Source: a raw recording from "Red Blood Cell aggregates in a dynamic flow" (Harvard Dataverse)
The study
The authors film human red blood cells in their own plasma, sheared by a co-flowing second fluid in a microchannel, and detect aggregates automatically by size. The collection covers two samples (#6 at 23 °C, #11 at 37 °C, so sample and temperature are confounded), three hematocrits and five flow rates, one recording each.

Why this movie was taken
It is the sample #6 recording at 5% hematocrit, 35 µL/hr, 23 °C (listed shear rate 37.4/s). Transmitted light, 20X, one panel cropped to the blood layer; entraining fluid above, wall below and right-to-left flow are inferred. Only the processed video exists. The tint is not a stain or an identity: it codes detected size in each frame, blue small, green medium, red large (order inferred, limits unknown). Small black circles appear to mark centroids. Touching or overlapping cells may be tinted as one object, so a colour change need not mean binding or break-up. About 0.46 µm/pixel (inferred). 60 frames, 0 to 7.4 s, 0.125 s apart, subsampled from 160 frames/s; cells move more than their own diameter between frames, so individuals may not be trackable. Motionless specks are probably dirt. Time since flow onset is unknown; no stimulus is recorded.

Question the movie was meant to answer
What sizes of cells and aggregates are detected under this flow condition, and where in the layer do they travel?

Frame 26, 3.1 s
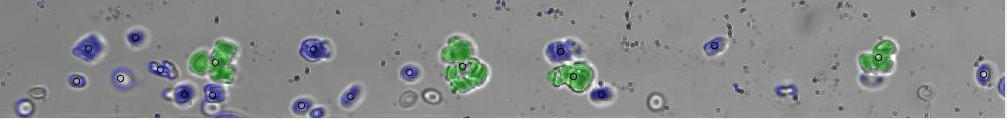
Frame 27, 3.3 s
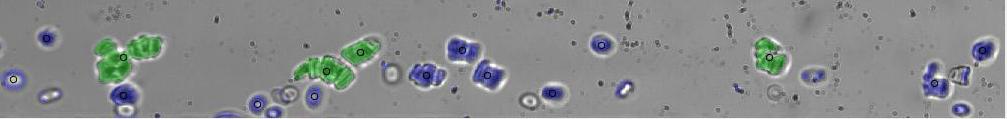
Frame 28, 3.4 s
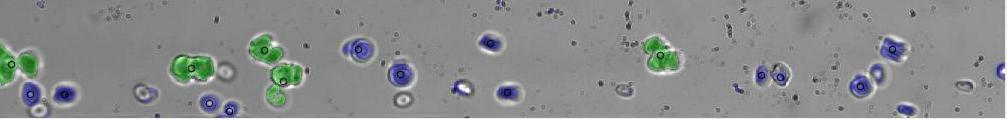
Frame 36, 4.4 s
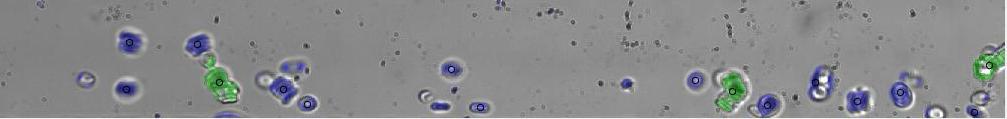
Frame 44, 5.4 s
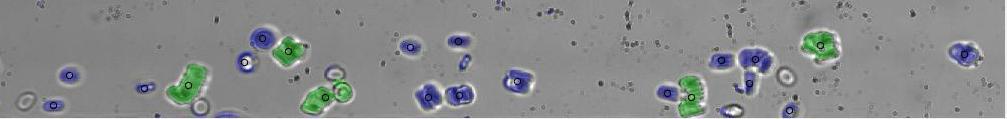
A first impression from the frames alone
Candidate shear break-up: a chain about 39 µm long moves as one, then parts at two new steady speeds. The notes found no clear rupture, but this track deserves a re-check. At 4.0-4.1 s a medium cluster and a box-shaped small stack lie in contact in one row about 39 µm long. From centroid marks, both advance about 28 µm per 0.125 s, then about 26-27 µm per interval to 4.4 s, with spacing almost unchanged (about 18, 18 and 16 µm). From 4.6 s the matched successors open to about 25, 29, 43, 54 and 63 µm, the leader at about 32 µm per interval and the trailer at about 25 µm. Two unbound clusters passing at constant unequal speeds should not first hold their spacing for 0.375 s. A bond that equalises the speeds and then fails would give this pattern. The leader turned from oblique to upright just before the gap opened, when the load on a link changes. Until then the chain was counted as one medium and one small object, so a large aggregate may also have been missed. Rotation shifts centroids, the pale cell may only overlap the chain, and the 4.6 s match is probable rather than certain.

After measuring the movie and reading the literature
A touching red-cell chain parts under shear
In one tracked event, two touching clumps of red blood cells travel at one shared speed for three frames, then a gap opens and they drift apart at two different speeds; a weak bond giving way would explain this, but the bond itself was not seen.

Whether a bond broke cannot be tested directly: the depth of each clump, the full-rate images and any neck are missing. What is seen is one event in one movie. Red cells stick weakly in plasma and shear can part them; the first reader proposed such a parting.

In frames 33-35 a lobed cluster leads a small stack. Both advance 61 px per frame, spacing stays at 41-42 px, and edges are 2-6 px apart. By frame 36 background shows between them and the gap is 13 px, so it opened between 4.25 and 4.375 s, not at 4.6 s. The leader turned in that same step, which disguised the gap in centroid spacing; turning before parting is not shown. Later speeds are 69 and 57 px per frame. Carried backwards, that motion predicts a spacing of -10 px at frame 33, where 41 is seen, so constant unequal speeds fail.

A bond fits: shear was pulling on the contact, the shared speed lies between the later two, and the stack slowed when left behind. Of 39 other tracks, 1 slows as much; of 29 free pairs, none goes from flat spacing to fast parting. Among touching pairs found by a search that recovers this event, flat spacing before wide parting occurs in 1 of 2, or 1 of 5 with a looser limit.

Several measurements weigh against it. Four of 29 free pairs change relative speed as much, and 4 of 39 tracks speed up as much as the leader. Objects at one image height differ about twofold in speed, because the view collapses a channel 60 µm deep; apparent contact may be overlap. In the slower 5% movie, a rouleau passing a stack shows relative speed 8.4 before, 4.9 during and 7.0 px per frame after contact. Touching alone may therefore couple speeds partly, and my earlier reading of that control as uncoupled was wrong. I lower bond failure to about 55%.

The signature repeats in 0 of 3 opened movies, two of which could not be tested fairly. One shows a plainer break-up through a thin neck (by eye).

Absolute rates are unsafe: image shear at 0.125 s per frame is 5-7 per second against 37.4 listed.

The linked paper could not be read. PMC6053157, from the same group, already says aggregates form and break apart under shear. What remains is one measured instance, and a reminder that size labels counted one touching chain as two objects.

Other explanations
1. Touching clusters coupled by flow or brief contact, no lasting adhesion (about 22%). For: in 5H_Q7_5_6 a rouleau passes a small stack; measured frame by frame, relative speed is 8.4 px/frame before (one step), 4.9 while in contact (frames 16-21) and 7.0 after (frames 22-28), so contact cut it by about 30-40% (computed from a check positions). My earlier end-point averages hid this, and fixed-row centroids of a turning rouleau add error. Weak adhesion in the control is not excluded. Against: coupling there is partial; here relative speed is 0.6 px/frame while joined and 12.7 later, in the pulling orientation.
2. Unbound objects whose depth or height changes by coincidence (about 17%). For: channel 60 µm deep (PMC6053157); a speck at y about 83 moves 114.8 px/frame past the chain, tracks at y 76-100 span 47-97, and 4 of 29 free pairs change as much. Against: flat spacing then rapid parting in 0 of 29 free pairs, and the change coincides with gap opening.
3. Swapped identity at frames 36-38 (about 4%). Against: the gap is already open at frame 36 and no other candidate is near.
4. Constant unequal speeds: excluded for the marked tracks (under 2%).
5. Tint artefact: the tint labels one touching chain as two objects, but gap and motion are in the grey image.

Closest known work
Nearest: PMC6053157 (opened, passages). Same group, set-up type and flow rates; states that aggregates form and break apart under shear. Left as new: one tracked parting with speeds before and after; nothing new in kind.
PMC9763627 (opened, passages): model of fibrinogen cross-bridges in two-cell aggregates matched to optical-tweezers pull-apart forces. Differs: two cells and forced pulling, not clusters in a sheared stream. It cites a simulation of aggregation and dissociation in shear (Zhang, Johnson and Popel 2008), not opened.
PMC5355999 (search opening only): aggregates in bifurcating microflows, sizes by image processing.
PMC9938206 (search opening only): fibrinogen-mediated adhesion measured between red cells; not flow break-up.

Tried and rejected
Automatic contact searches in checks missed the known main event (a check also missed the visible break-up in 5H_Q7_5_6), so their nulls do not count; a check recovers the event and is used.
My first statement that the control pair's speeds were unchanged is withdrawn.
The pair null in a check (4 of 34) included the event's own later tracks; a check removes them (4 of 29).
Band correlation as a local speed reference is poor because depth mixes speeds. First shear fits were spoiled by stationary dirt; a check uses selected rows.
Time base: at 0.125 s per frame image shear is about 5-7/s against 37.4/s listed (ratio 5.6; 6.0, 4.2, 2.4 in the others). Either the listed shear or the interval does not describe these frames; only per-frame values are relied on.
Projection and excerpting: transmitted light collapses 60 µm of depth, so apparent contact could be overlap at different depths; subsampling (a displacement of about 60 px between frames) hides the instant of parting and could let identities swap. Halving of size, tint and compression blur the neck. There is no averaging of frames in the export as recorded. These cannot create the gap at frame 36, but they could make unbound objects look joined.

